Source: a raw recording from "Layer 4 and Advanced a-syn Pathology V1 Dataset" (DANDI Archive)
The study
Alpha-synuclein preformed fibrils, which seed Lewy-like aggregates, were injected into mouse primary visual cortex (V1), and neuronal calcium was imaged there in live mice months later: layer 4 at 3-6 months, and another mouse line at a later stage.

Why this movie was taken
It is one of many runs collected to follow V1 activity after injection; nobody chose it for what it shows. It is a spontaneous activity run in live Scnn1a-Cre:GCaMP8s mouse 1087, 6 months after injection; the file does not say whether this mouse got fibrils or was a control. Two-photon imaging of GCaMP8s, a calcium indicator mainly in layer 4 excitatory neurons, brighter when they fire; aggregates are not labelled. Left: fluorescence, fixed contrast. Right: same field, rise above each pixel's 30th percentile in this clip (dF/F), black 0% to white +142%; fine speckle is noise, embossed edges are tissue motion. Excerpt of 59.6 s (raw frames 1992-2591 of 3000, 10 Hz); 4 raw frames averaged per frame, 0.4 s apart, so fast events are blurred. Frames rigidly aligned and smoothed; bleaching not corrected. No scale; the picture may be rotated or mirrored.

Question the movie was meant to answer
Without a reported visual stimulus, which cells in this field change in calcium signal, if any, when, and are changes isolated or shared between cells?

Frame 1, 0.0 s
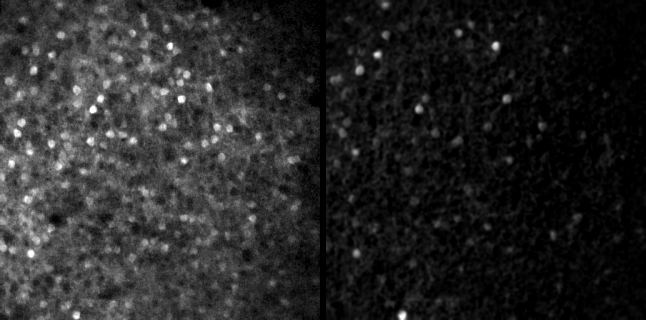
The field is a sheet of living mouse V1 in which layer 4 excitatory neurons carry GCaMP8s. In healthy cortex these cells receive visual drive from the thalamus and excite one another and layer 2/3, while local inhibition limits how many fire together. Spikes open voltage-gated calcium channels, and calcium binding to GCaMP8s brightens the soma; the signal then decays more slowly than the spikes, so each flash stands for one spike or a burst. With no reported stimulus, the run probes ongoing activity, set by thalamic input, recurrent excitation and probably arousal. Fibril-seeded pathology could alter that balance, but this mouse's treatment is unknown and aggregates are unlabelled.

At the start, activity is sparse and distributed. Roughly a dozen somata stand clearly above their own baselines, with fainter ones among them, while most neurons are near baseline. Several neurons bright in raw fluorescence show little rise, so their brightness probably reflects indicator expression or resting calcium. The neuropil between cells is barely raised, which argues against a strong population-wide event now. Active cells are mostly in the better-labelled part of the field; weak signal elsewhere may hide others. One frame cannot tell whether these transients are starting or decaying, or whether they share a cause.

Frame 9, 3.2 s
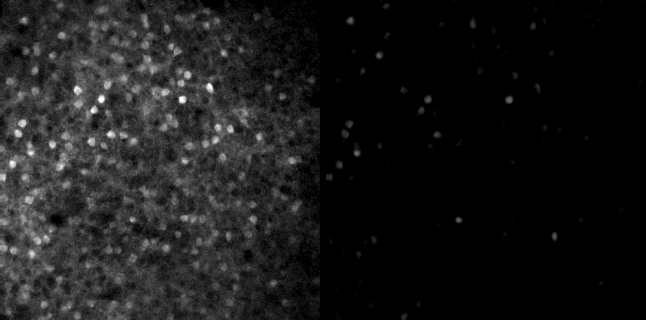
Layer 4 neurons fire in a staggered sequence rather than as one volley. The brightest cell near the top of the field loses about half its rise within 0.4 s and most of it by 0.8 s, while the cell at the bottom edge peaks at 0.4 s and has lost about two-thirds by 2 s, so both were probably ending bursts as calcium was cleared and unbound from GCaMP8s. A left-flank group brightens between 0.4 and 1.6 s; another soma, partly active at the start, dips and then peaks near 2.0 s. In one adjacent pair, the initially brighter cell weakens while its neighbour strengthens, so proximity alone does not set timing.

The whole field brightens around 1.2–1.6 s and darkens by 2.8–3.2 s. Resting somata dim almost as much as the neuropil around them, so this is mainly a change in whole-image brightness and not good evidence for synaptic drive coming and going. Allowing for it, a dozen or more somata are still raised at 3.2 s, and the active set has barely shrunk.

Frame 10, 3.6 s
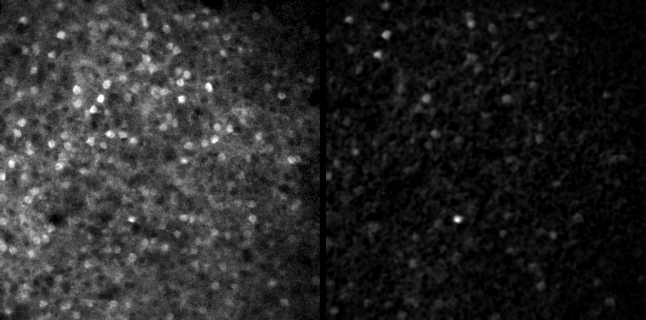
A few layer 4 neurons start or strengthen their activity while others wind down, so the active set turns over within 0.4 s. The isolated soma in the middle of the field, already modestly raised, becomes the brightest cell here, probably because a fresh burst added calcium to an ongoing transient. A neuron near the top of the field climbs from faint to clearly active and its active neighbour strengthens slightly, while the left-flank group loses much of its rise. That fall fits calcium clearance after a burst.

Diffuse signal also returns across the field, along with several faint somata. Neuropil gains about 25%, but resting somata gain about 19% in the same step, so most of it is a whole-image brightness change and only a small part could be calcium in axons and dendrites. The faintest cells are therefore weak evidence for firing. The central cell's jump greatly exceeds that background and is more securely cell-specific.

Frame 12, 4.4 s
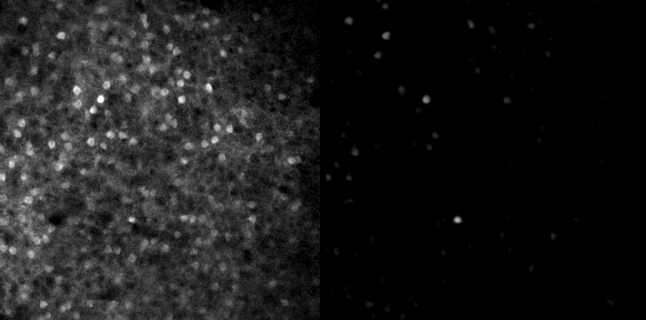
Layer 4 stays sparse, with a few neurons holding elevated calcium and no fresh volley. The isolated central soma climbs to a peak at 4.0 s and is only modestly lower by 4.4 s, probably because spiking continued briefly before calcium clearance began to win. A neuron in the upper-central group strengthens by 4.0 s and keeps its rise at 4.4 s, which points to fresh firing of its own; a nearby cell is weakly raised too, but other bright, well-labelled neighbours do not join. One of the upper-left cells fades steadily, consistent with a burst ending. Strong activity therefore remains cell-specific.

The diffuse signal collapses across the field within 0.8 s, by about 18% in neuropil and 14% in resting somata. Because quiet cell bodies follow the neuropil so closely, this is mainly whole-image dimming. It hides the faint somata without showing that they stopped firing.

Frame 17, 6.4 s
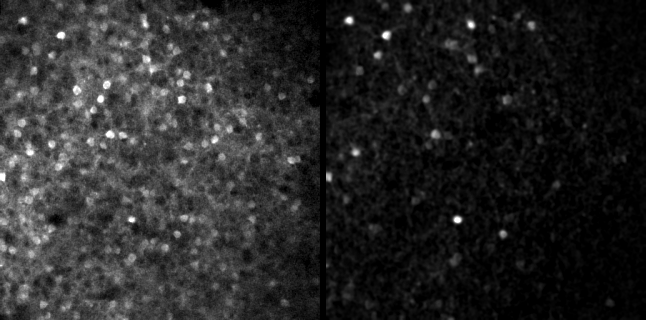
Layer 4 keeps a small active set and then enlarges it, with different neurons joining at different times. The isolated central cell dips at 4.8 s, jumps back up by 5.2 s and stays bright through 6.4 s, which suggests renewed or repeated spiking. Most other active somata fall at 4.8 s little more than the field as a whole, so this darkening is not a general lull.

Recruitment is staggered: a mid-upper soma rises by 5.6 s, a left-flank neuron by 6.0–6.4 s, and a left-edge cell and one beside the central soma by 6.4 s. The upper-left cells peak out of step, and one dims before rising again. Meanwhile the upper-central neuron active at 4.4 s keeps fading, so no single shared drive lifts every cell.

The background gains about 25% between 4.8 and 5.2 s, but resting somata gain about 19%, so most of that rise is a whole-image brightness change. An arousal-linked increase in drive could account for at most the remainder, and behaviour is not shown here.

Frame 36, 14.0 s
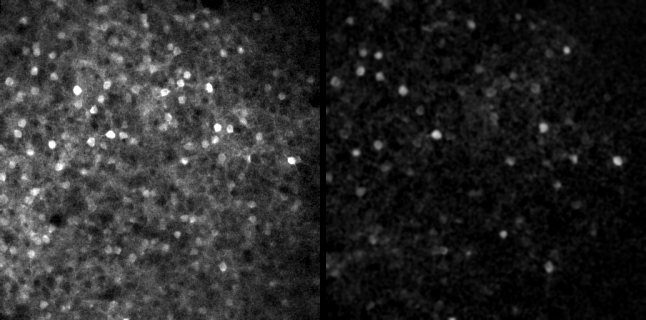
Layer 4 turns over most of its strongly active set within a few seconds, with individual neurons holding bursts of very different length. The isolated central soma declines from 6.8 s but is still bright at 7.6 s, when a cell close below it brightens briefly; both are near baseline by 10.4 s. The upper-left pair that dominated at 6.4 s also winds down, one of them only after 8 s.

One upper-left neuron begins rising by 8.8–9.2 s, peaks around 10.8–11.6 s and declines by 14.0 s. A faint process above its soma brightens too, probably a dendrite carrying calcium from back-propagating spikes. A top-middle neuron holds a strong signal until about 12.4 s. The left-flank neuron stays raised throughout, strongest near 8–9.6 and 12.8 s; that outlasts a single GCaMP8s transient, so it probably fired repeatedly.

By 12.8–14.0 s right-flank neurons join, one peaking sharply at 13.6 s, and a lower-right cell appears at 14.0 s. Left-side cells remain active, so this is not a simple travelling wave. Diffuse signal stays weak, with a slight local rise in the upper middle at 14.0 s.

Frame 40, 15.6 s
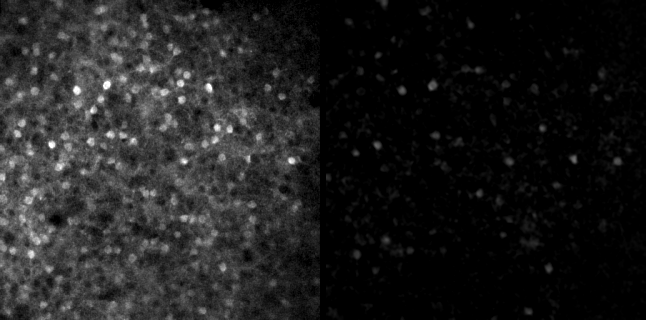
Layer 4 becomes quieter as several bursts run down, while a few neurons fire on their own schedules. The brightest left-central soma at 14.0 s dims stepwise through 15.6 s, and cells in the upper-left cluster, on the right flank and at lower right also weaken. This gradual fall fits calcium leaving GCaMP8s after spiking slows. A left-flank neuron declines more slowly, so further spikes probably prolong its signal.

Recruitment continues alongside this decay. A right-flank neuron strengthens at 14.4 s and stays raised, a neighbour to its left is clearer by 14.8 s, and a mid-field cell appears at 15.2 s, then weakens within 0.4 s. One upper-left soma, barely raised at 15.2 s, becomes among the brightest at 15.6 s.

The whole field darkens at 15.6 s, by about 9% in neuropil and 6% in resting somata, so much of that drop is common to all tissue and says little about synaptic drive. The late riser moves against it, which favours cell-specific firing.

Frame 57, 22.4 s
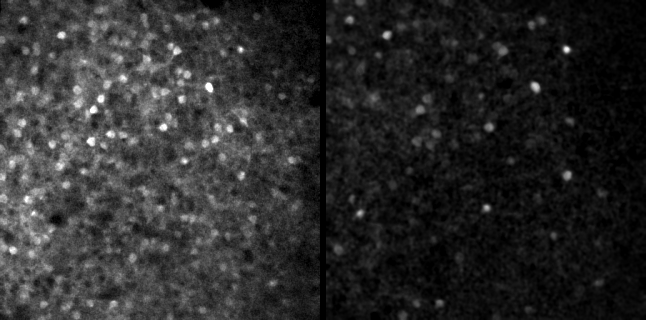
Layer 4 falls into its deepest lull so far, then rebuilds activity through a different set of neurons. One upper-central neuron bursts at 16.4 s, with thin processes on either side that are probably dendrites, and a right-flank cell with faint processes follows at 16.8 s. From 17.6 to 18.8 s almost no soma stays clearly raised, down from about ten at 15.6 s. The frames also darken, but allowing for that the somatic lull remains, so network drive probably waned.

Recovery is staggered. An upper right-central neuron, faint at 18.0 s, climbs at 19.2 s and stays bright from 20.0 to 22.4 s, probably through repeated spiking. Three upper-left cells are active together at 20.0 and 21.2 s; by 22.4 s one strengthens while the others weaken. A left-central soma is strongest at 20.4–21.2 s, whereas one just above it rises, fades and returns.

By 22.4 s dispersed cells have joined at upper right, right, lower middle and left. The diffuse swell that accompanies them lifts resting somata nearly as much as neuropil, so it is mainly whole-image brightness. The cells' unequal responses favour selective recruitment over a uniform volley.

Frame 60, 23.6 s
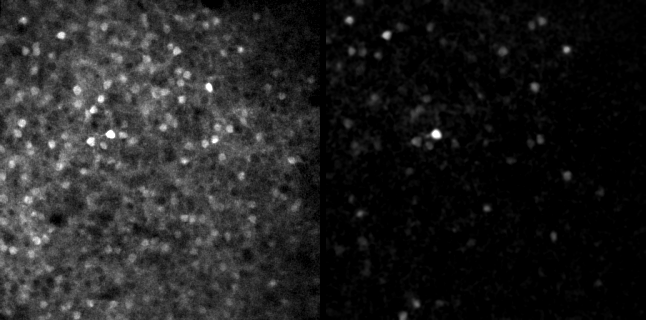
One left-central layer 4 neuron fires an intense burst largely on its own as several other active cells wane. Its soma, only modestly raised at 22.4 s, jumps by 22.8 s and peaks at 23.2–23.6 s. Faint processes running up and to the left brighten with it, probably dendrites in which back-propagating spikes open calcium channels. They partly dim by 23.6 s while the soma stays bright; in other neurons, thin dendrites clear calcium faster because of their high surface-to-volume ratio. The soma's plateau may reflect continued spiking or slow clearance.

Close neighbours rise only weakly, so the burst is not a local volley. The upper right-central neuron, the mid-field soma and a right-flank cell wind down, while an upper-left cell strengthens and small somata join at right-centre and the bottom edge.

The field darkens by 23.6 s, but resting somata fall by about 7% against 10% in neuropil, so this is mostly a brightness change common to all tissue and not a clear lapse of shared drive.

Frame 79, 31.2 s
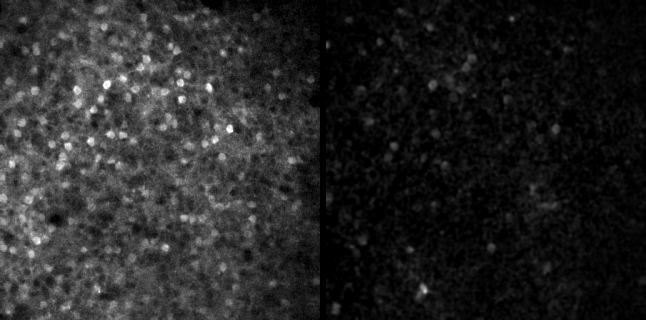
Layer 4 recruits a local group of neurons, then slides into a lull as its long burst finally ends. The left-central soma is still near its peak at 24.8 s, then falls over several seconds with partial rebounds at 26.8 and 28.4 s, and is only modestly raised by 30.0–31.2 s. GCaMP8s usually decays faster than this after brief firing, so continued spiking at a falling rate probably stretched the signal, although slow calcium clearance remains possible.

By 24.8 s several adjacent left-edge cells brighten together. They remain raised at 26.0 s, then fade by 28.8 s. Shared local input or mutual excitation could explain this clustering, but it did not engage the whole field: right-central and mid-field somata join separately by 26.0 s, an upper-right neuron dims before rebounding at 26.8–28.8 s, and an upper-middle neuron joins abruptly at 28.0 s.

By 30.0 s most somata are near baseline, beneath weak diffuse signal that may include motion. An elongated structure near the bottom, perhaps a soma with a dendrite, is emerging by then and stands out at 31.2 s.

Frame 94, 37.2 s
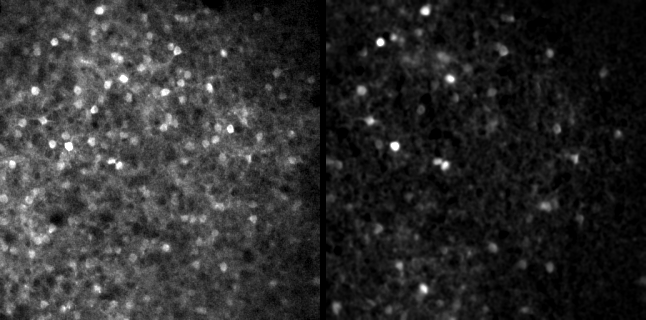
Layer 4 climbs out of the lull by adding neurons one at a time, and several hold their calcium high for seconds. An upper-left soma is already strongly raised at 32.0 s, climbs further by 34.0 s and is still intense at 37.2 s. A left-central soma, a different cell from the one that burst earlier, is moderate at 34.0–34.4 s and reaches its peak at 34.8 s. These plateaus probably reflect repeated spiking, although saturated contrast hides further rises. The small structure near the bottom also stays bright throughout, which favours a firing neuron over a passing motion artefact.

Two touching cells below the left-central soma rise by 34.4 s, dip together, then strengthen by 37.2 s, perhaps through shared input. A top-edge neuron becomes intense from 35.6 s. Several upper cells are active at 36.0 s, but by 37.2 s one intensifies while its neighbours fade, and a right-flank neuron joins late.

The field as a whole brightens at 35.6 s, sinks by 36.8 s and brightens again at 37.2 s, yet the strongest cells hold through these swings, so their bursts do not follow the diffuse signal.

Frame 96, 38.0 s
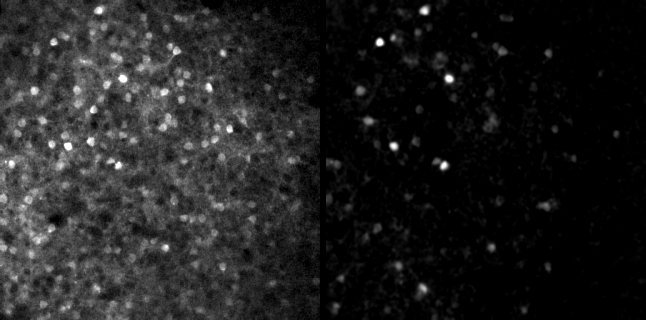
A handful of layer 4 neurons keep their calcium high while the field around them darkens. Neuropil falls by about 13% between 37.2 and 38.0 s, but resting somata fall by about 10%, so this is mostly a change in whole-image brightness and not a clean loss of synaptic drive.

Allowing for it, the intense upper-left, upper-central and left-central somata hold or slightly strengthen, which favours continued spiking. The small bottom structure weakens a little, as calcium clears, and a left-flank cell changes little overall. A right-flank cell had already faded by 37.6 s, before most of the darkening, so its fall is more likely its own.

In the touching pair, the left partner fades stepwise while the right stays bright, so any shared input does not keep them locked together. A soma beside the left-central cell is faintly visible as the background falls, which is weak evidence for firing of its own.

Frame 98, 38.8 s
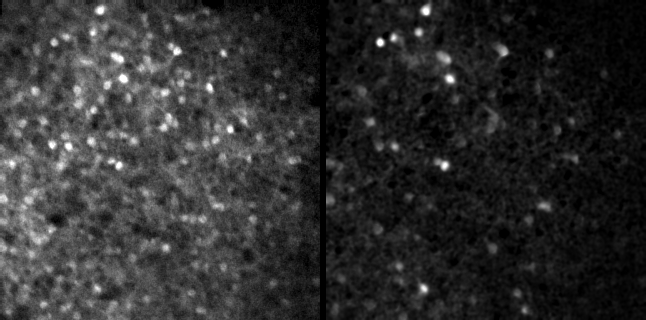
Individual layer 4 neurons keep moving in opposite directions while diffuse signal returns across the field within 0.4 s. Resting somata brighten along with the neuropil, by about half as much, so part of the rise is whole-image brightness. Blur at 38.8 s, with dark rims beside bright somata, shows that focus or position changed too. Renewed synaptic drive could add to this but cannot be separated from it.

The upper right-central neuron is the more secure recruit: it brightens at 38.4 s, before the blur, together with a faint process below it, probably a dendrite. An upper-central soma or touching pair above the persistently bright cell strengthens mainly at 38.8 s, as does an upper-left soma; firing is plausible, but displacement may exaggerate both.

Against this rise, the left-central soma dims stepwise, consistent with its spiking slowing, and a left-flank cell fades. The right partner of the touching pair stays bright while its neighbour briefly rebounds, so their coupling remains loose.

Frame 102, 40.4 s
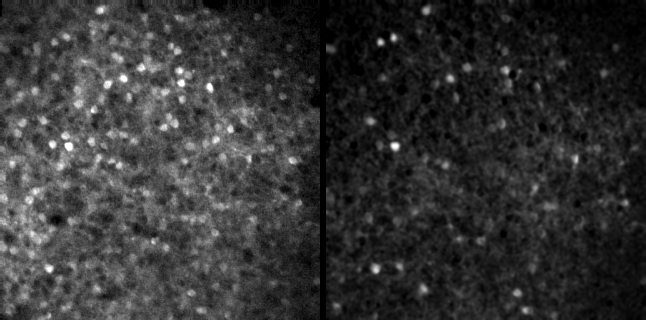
Layer 4 hands its strongest activity to other neurons, again one cell at a time. The left-central soma re-brightens by 39.2 s and peaks near 39.6 s, probably through new spikes, then holds a lower level through 40.4 s.

The persistently bright upper-central cell and the right partner of the touching pair fall abruptly at 39.6 s, as spiking probably slowed. A soma to the pair's left joins weakly, while a left-flank neuron brightens with a short process, probably a dendrite. Another upper-central cell emerges at 39.6 s, strengthens, then fades by 40.4 s. A right-flank neuron jumps at 40.0 s, with no matching change around it.

At 40.4 s the whole field brightens, by about 13% in neuropil and 10% in resting somata, so this is mainly a brightness change common to all tissue. A lower-left soma appears abruptly with it; its jump far exceeds that background, favouring its own burst.

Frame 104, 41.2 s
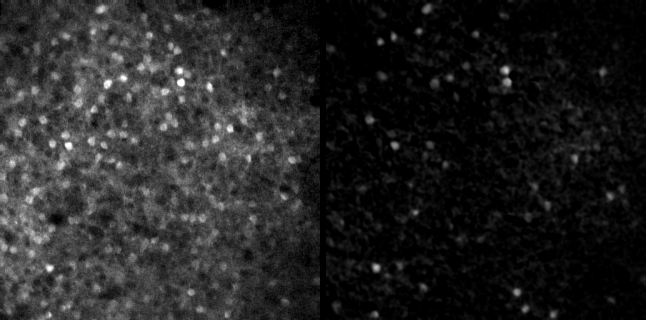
Two adjacent upper right-central layer 4 neurons fire in overlapping succession. The lower cell was already weakly raised at 40.0 s; the upper one appears at 40.4 s, becomes the brightest cell at 40.8 s and then weakens, while its lower neighbour climbs more slowly and is strongest at 41.2 s. One may excite the other, or shared input may reach them with different strength, but 0.4 s sampling cannot separate these. Tissue shift left a dark rim beside them at 40.4 s, so the first rise may be exaggerated; the lower cell's rise while the field darkens is more secure.

Neuropil falls by about 15% from 40.4 to 41.2 s, but resting somata fall by about 13%, so this is almost entirely a whole-image brightness change. The left-central soma and the upper-left pair dim, the left-central one by more than this, consistent with spiking slowing and calcium clearing. The lower-left soma strengthens at 40.8 s and eases by 41.2 s, supporting its own burst. Meanwhile a right-flank cell and a soma to the right of the left-central neuron emerge by 41.2 s, so recruitment continues.

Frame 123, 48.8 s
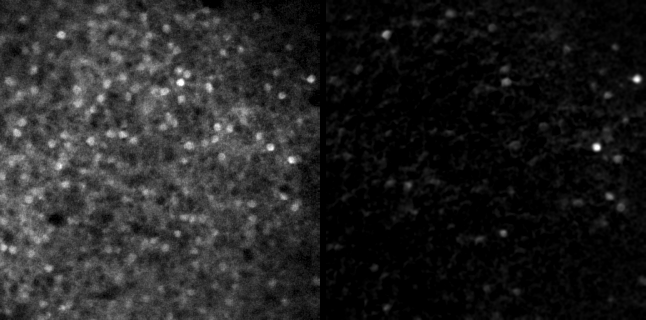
Layer 4 thins out and then re-engages with a different set of neurons, now strongest on the right flank. The left-central soma and most upper-left cells are near baseline by 42.4 s. A lower-left cell flickers on until about 46 s, and a bottom-edge cell bursts at 42.8 s before declining. The upper cell of the right-central pair fades to a modest level at 42.0 s, then bursts again at 42.4 s and stays intense to 44.8 s, probably through repeated spiking, while its lower neighbour dips and partly recovers. Their different time courses weaken the idea of simple serial excitation.

By 46.4 s the upper cell has dimmed and a right-flank soma, briefly active at 42.4 s, bursts, with a right-edge cell beside the vessel-like gap; an upper-left cell has joined from 46.0 s. Two more upper-right somata join at 46.8–47.2 s and weaken by 48.8 s. The whole field brightens at 47.6 s, after they had started, so that swell did not recruit them. The right-flank and right-edge bursts outlast it, favouring their own sustained firing.

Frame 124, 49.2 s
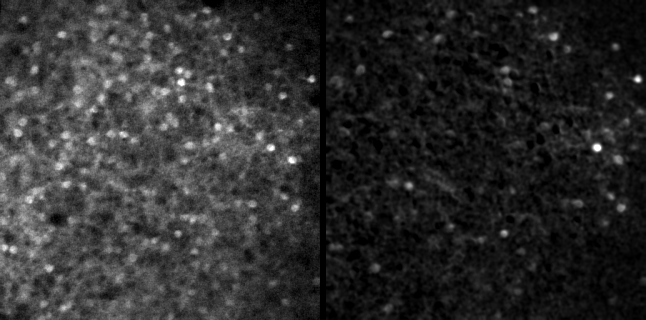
Layer 4's apparent diffuse rise within 0.4 s is mostly optical. Neuropil gains about 12% and resting somata about 9%, so much of it is common to all tissue. At the same time many labelled somata, especially in the right-central region, drop below their own baselines and appear as cell-sized dark gaps. Calcium clearance would not readily push so many resting cells down at once, whereas a small axial shift would move them out of plane. A renewed synaptic drive could still contribute a little.

Against this background, an upper-right soma and one at the top edge emerge clearly, though either could have come into focus as well as fired. A left-central soma that was already faintly raised at 48.8 s strengthens, so new spiking there is more plausible.

The right-flank neuron stays intense, consistent with its sustained burst, and the right-edge cell remains active. Farther down that flank, one cell of a neighbouring pair fades while the other strengthens slightly, and the upper-left soma dims, so timing still differs between cells.

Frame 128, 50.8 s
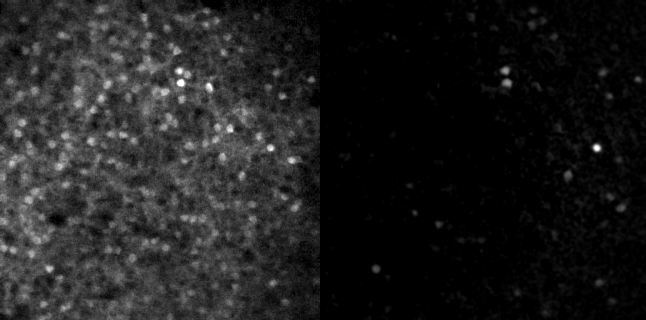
Layer 4 fires a few cell-specific bursts while the tissue appears to return to its usual focal plane. Cell-sized dark gaps persist through 50.0 s, then largely fill by 50.4 s as right-central somata reappear in raw fluorescence. Their return while neuropil dims supports the earlier focus reading. Neuropil reaches its floor by 50.8 s, so much of its preceding swell was probably optical too.

The upper right-central pair re-engages: the upper soma jumps at 49.6 s, the lower by 50.0 s, and both weaken by 50.8 s. Shared input or one exciting the other could explain this order, but the focus excursion may exaggerate the lag. A lower-left soma peaks at 49.6–50.0 s, then dims as the left-central soma also fades, consistent with calcium clearance.

The right-flank neuron stays intense throughout, which favours sustained firing. Below and to its left, another soma emerges at 50.4 s and persists against the falling background, probably through its own weak firing.

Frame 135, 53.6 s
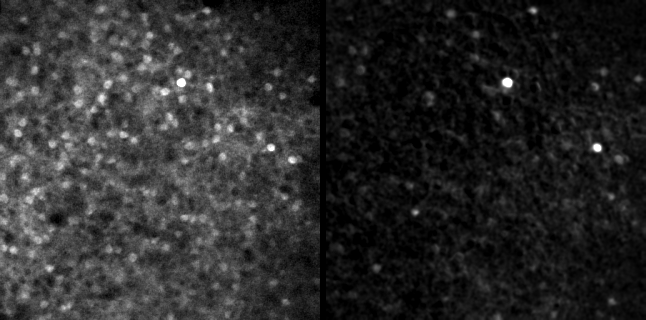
Layer 4 concentrates its strongest activity in two separate neurons. The lower cell of the upper right-central pair dims with its partner at 51.2 s, then climbs from 51.6 s and is intense from 52.0 through 53.6 s, probably by firing repeatedly. The upper cell instead keeps fading, to near baseline by 52.4 s. The lower cell's main burst therefore does not need sustained firing by its neighbour, which further weakens simple serial excitation.

The right-flank neuron dims slightly at 51.2 s, then brightens again, consistent with renewed spiking. Faint signal on its left at 52.0–53.2 s may be a dendrite or nearby neuropil. The cell just beyond it stays weakly raised from 51.6 s, while the soma below and to its left fades by then.

Elsewhere recruitment is weak and staggered: a lower-left-central soma appears at 51.6 s and persists, and a lower-right soma, strongest at 51.2 s, fades. Diffuse signal grows modestly by 53.6 s, but its embossed texture suggests that tissue motion contributes. The two strong bursts began before it.

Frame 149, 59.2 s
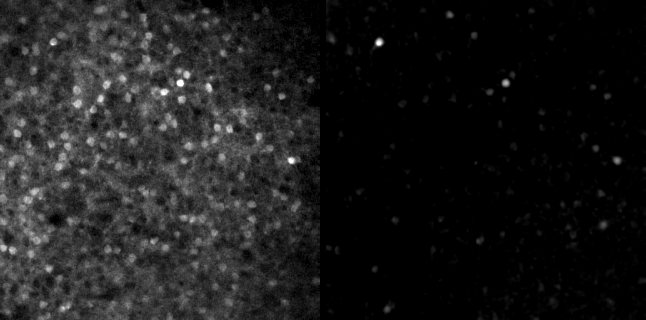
Layer 4 recruits a local cluster around the already bursting upper right-central neuron, then quietens in most other places. That neuron stays intense through 58.4 s and is still bright at 59.2 s. A close neighbour below and to its left emerges at 54.4 s and is intense by 54.8 s. Another neighbour, above and to the right, appears weakly at 54.4 s and peaks at 56.4 s; it is a separate cell from the former upper partner, which stays near baseline. Local excitation or shared input could explain this staggered overlap.

A top-middle neuron holds a strong signal from 54.4 to 57.6 s. The right-flank neuron winds down as the cell just beyond it, moderately raised until 56.4 s, bursts from 56.8 s, briefly with a thin process, probably a dendrite. A mid-field soma flashes at 57.2 s and is largely gone by 58.4 s.

The field is bright at 56.4–57.6 s and much darker by 58.4–59.2 s. Resting somata fall nearly as much as neuropil, so this is mainly whole-image brightness, and cell-sized dark gaps suggest some focal change. Against it, an upper-left soma climbs from 58.4 s to become the brightest at 59.2 s, with a faint process. Strong activity remains mostly cell-specific, with occasional local overlap.

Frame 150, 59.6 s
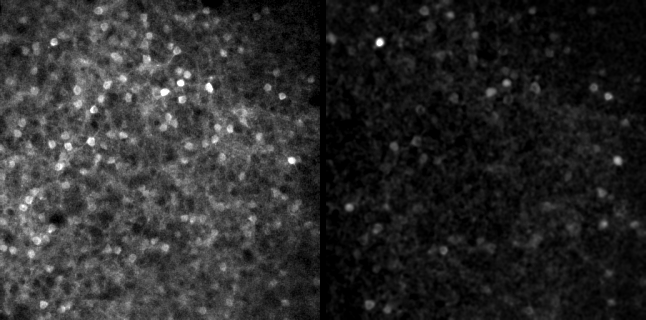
Layer 4 ends the clip with little new firing that can be trusted, because the field brightens sharply within 0.4 s. Neuropil gains about 22%, but resting somata gain about 16%, so most of that lift is whole-image brightness. Several well-labelled right-central somata dim in raw fluorescence as others sharpen, so a focal shift probably contributes. That makes the faint, ring-shaped somata weak evidence for firing.

A left-flank neuron is the clearest recruit, jumping from near baseline far above that background. The upper-left soma stays intense, probably through continued spiking, and one of two adjacent upper-right cells strengthens. In the right-central cluster, the bright soma loses over a third of its rise, consistent with its burst ending, while its lower-left neighbour changes little. On the right flank, the previously sustained neuron fades and the cell just beyond it holds its level.

Over this minute, strong changes were mostly cell-specific and staggered, with occasional local overlap. Whether fibril pathology shaped this pattern cannot be judged here.

